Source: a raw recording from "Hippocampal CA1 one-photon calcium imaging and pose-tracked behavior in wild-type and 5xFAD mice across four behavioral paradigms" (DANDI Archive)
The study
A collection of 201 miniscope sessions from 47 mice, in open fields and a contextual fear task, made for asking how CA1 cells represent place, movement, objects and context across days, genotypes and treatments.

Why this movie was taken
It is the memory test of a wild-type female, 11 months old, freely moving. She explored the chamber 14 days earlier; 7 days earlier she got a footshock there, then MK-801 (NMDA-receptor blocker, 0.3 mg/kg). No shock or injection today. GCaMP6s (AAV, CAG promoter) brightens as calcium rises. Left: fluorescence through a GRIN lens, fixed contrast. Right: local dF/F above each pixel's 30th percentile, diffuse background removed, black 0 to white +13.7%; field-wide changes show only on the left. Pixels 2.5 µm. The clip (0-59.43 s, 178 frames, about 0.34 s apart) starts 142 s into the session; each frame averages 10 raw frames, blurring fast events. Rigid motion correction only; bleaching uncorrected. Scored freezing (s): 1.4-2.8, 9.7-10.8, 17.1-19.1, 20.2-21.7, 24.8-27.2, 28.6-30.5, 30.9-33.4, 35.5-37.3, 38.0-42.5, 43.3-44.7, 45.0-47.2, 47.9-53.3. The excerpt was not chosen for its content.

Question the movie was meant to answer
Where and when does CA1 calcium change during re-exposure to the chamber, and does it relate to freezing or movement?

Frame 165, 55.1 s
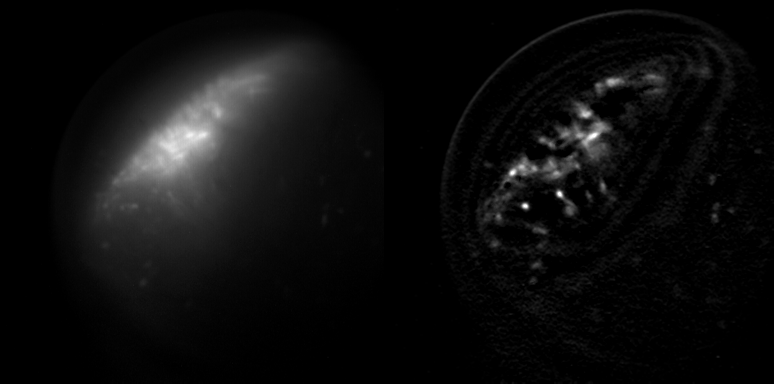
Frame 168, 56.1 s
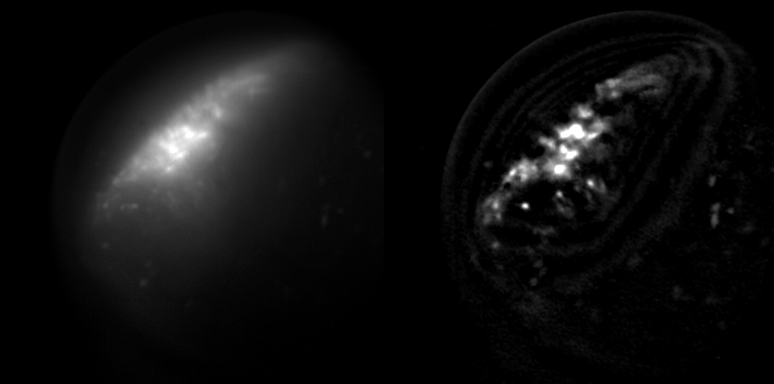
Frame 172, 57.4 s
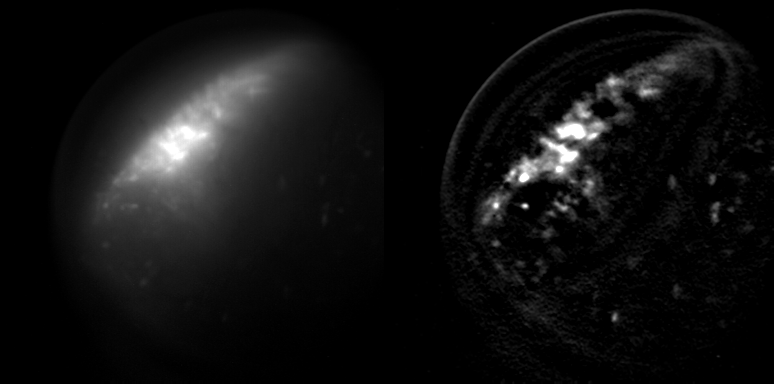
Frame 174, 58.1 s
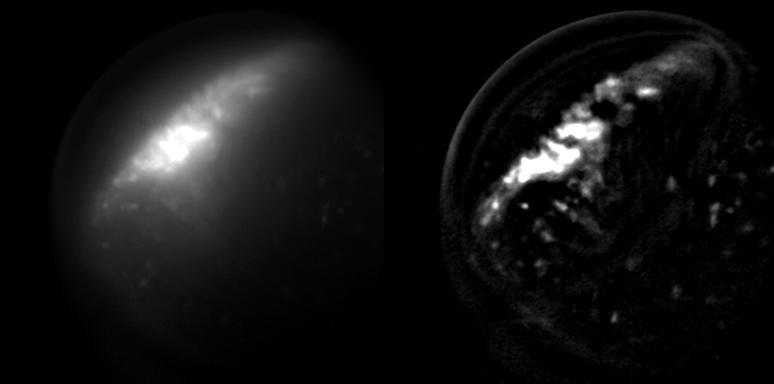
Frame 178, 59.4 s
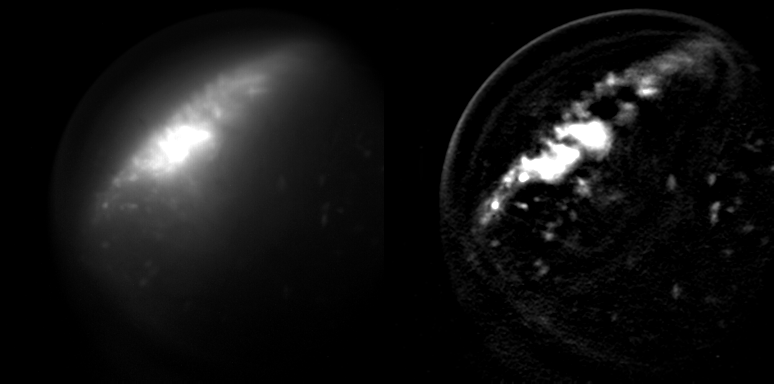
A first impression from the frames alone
Multi-focal burst fuses into a saturated plateau over about 0.2 mm as movement resumes. Frames: foci ignite at 55.4-55.7 s, the tissue between them fills by 58.1 s, and a rounded side patch joins by 58.8 s. The burst is still at ceiling at the last frame, and raw fluorescence clips. Established: CA1 activity is usually sparse, so dense contiguous recruitment is unusual, though one-photon scatter can merge separate cells. Inference: place- or movement-related co-firing, a hypersynchronous or epileptiform event, or an expression-related microwave. Separate foci followed by in-filling fit a single travelling front poorly.

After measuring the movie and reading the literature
Hippocampal patches light up together as movement resumes
Once in this clip, as the mouse left its longest freezing bout and began to move vigorously, the whole imaged field brightened by about half and several neighbouring spots that had earlier lit up separately came on within seconds of one another, blurring into what looked like one burst because the display reached its limit.

This rests on one event, after 1 of 12 freezing exits, and tests of cause could not be run: there is no position, LFP, calcium-independent channel or unclipped data, and the clip ends just after the peak.

The mouse stops its longest freezing bout at 53.3 s and its body motion index climbs from 40 to 572, the highest in the clip. From 53.4 s the whole field brightens, reaching 54% above its starting level at 58.8 s. About two seconds into this ramp, separate foci in the cell band pass the display ceiling. A lower-left patch follows at 57.4-58.1 s and a side patch at 58.1-58.8 s. The first reader saw a real sequence.

The plateau, however, is the display limit, and the two main patches stay separate at that threshold. The right panel also hides the field-wide rise: tissue away from the burst rose a median 29%, burst pixels at least 49%. Both signals have begun to fall by the last frame.

Could processing have made it? Fixed contrast made the plateau and much of the fusion, and ten-frame averaging hides fast firing or flashes. Rigid shifts and defocus are unlikely. Uniform gain does not fit, though my simulation matched the panel poorly.

The burst looks like a sum of separable sources. All 12 in-burst sources had been bright before, mostly at different times, with earlier patch correlations of -0.26 to 0.55. Still, their coming on together is more than independent timing predicts: 10 sources within 100 um against 7 before, p 0.004, using sources chosen beforehand.

The movement link is better supported for the field than for the burst. Field brightness follows motion in 4 of 5 other movies. In this clip, before the burst, it falls in freezing and rises outside it, but the whole-clip motion correlation is not significant, and it rose after only 8 of 12 exits. Local bright area tracks motion in only 2 of 6 movies. An apparent recurrence at the same site in another session barely exceeded chance, so I dropped it.

I infer movement-related activity of neighbouring sources, merged by scatter and display. Movement-associated CA1 calcium bursts are published, as is one-photon blur. A microwave is possible given virus and titre, though one front explains 12% of onset timing. Epileptiform activity would be expected to be larger or flashing. Neither is excluded. No source paper was found.

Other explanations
1. Brightness, gain or focus artefact (about 10% for the local burst; a larger unknown share of the field-wide rise). Against: a simulated 35% uniform gain put 0 of 2111 burst pixels over 13.7% (50%: 181), but that simulation matched the real panel poorly (r 0.14), and the gain map does correlate 0.61 with the bright-area panel. Dim pixels rise >100% while band pixels rise about 37%, so it is not one gain. Texture is stable. Blood-flow and axial contributions are untested.
2. Place-, context- or state-specific local assembly (about 13%, of which 8% is the narrower novel case). For: local co-activity p 0.004, 1 of 12 exits only. Against: a two-photon study found no anatomical clustering of place cells. Position is unavailable.
3. Expression-related microwave (about 9%). For: AAV, CAG, about 1e13 vg/mL, 300 nl, similar width, plateau-like activity, local co-recruitment. Against: published microwaves are confined patches travelling at 5-25 um/s under the synapsin promoter; here onset is multi-focal (plane R2 0.12), with a field-wide rise as movement begins. Not excluded.
4. Epileptiform or hypersynchronous event (about 6%). Kainate events show flashes, then waves of +218% lasting about 31 s. Here a +54% ramp without visible flashes, though ten-frame averaging would hide fast ones. Not excluded without LFP.

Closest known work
NEAREST: PMC6435325 (opened): CA1 GCaMP6 endoscopy in freely moving mice; calcium activity greater in exploration than quiet wakefulness, and most high-rate event bursts movement-associated. Same: more calcium activity with movement. Left as new: only one instance of a contiguous group of about 0.2 mm co-active at the end of a freezing bout, mechanism untested.
PMC5871355 (opened): one-photon microendoscope data carry large blurry background from out-of-focus neurons, neuropil, haemodynamics and z-drift, with overlapping cells and, if poorly removed, artificially high correlations between neighbours. Same: explains field-wide rise and merging. Different: not tied to movement.
PMC11265795 (opened): hippocampal microwaves, 200-300 um, 5-25 um/s, plateau-like, dependent on titre and promoter. Same: AAV indicator, similar size. Different: travelling, synapsin promoter, no movement link in the passages read.
PMC4770289 (opened): kainate epileptiform flashes and waves in CA1. Different: far larger, longer, drug-induced.
PMC12933062 (opened): no local clustering of CA1 place cells with two-photon; cites earlier work, some one-photon, claiming clusters.
PMC12405281 (opened): one-photon CA1 imaging in WT and 5xFAD mice during fear conditioning; the passages read did not describe a burst at freezing end.
PMC12517686 (abstract only): synchronous CA1 ensembles in windows of about 25 ms; a different time scale.

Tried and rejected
- Travelling front: plane fit R2 0.12.
- Uniform-gain artefact: simulation matched the panel poorly, so order-of-magnitude only.
- Residual motion and defocus.
- Motion correlation across the main clip: not significant.
- Same-site recurrence in the same mouse's open-field movie: withdrawn as evidence. Two hand-picked frames overlapped the burst mask by 65% and 96%, but the median over 60 sampled frames is 55% against 41% expected from the mask's share of the bright band, and 21 of 60 reach 65%.
- First co-activity test (12 of 12 in-burst, null maximum 10) was biased by choosing sources from the burst; replaced by pre-f155 selection.
- Recruitment outside the burst: 6 of 42 sources at f177, 8 at an earlier peak.
- Local area against motion in other movies: mostly negative.
- One script failed and was rerun.
- True peak amplitude: not measurable because of clipping.

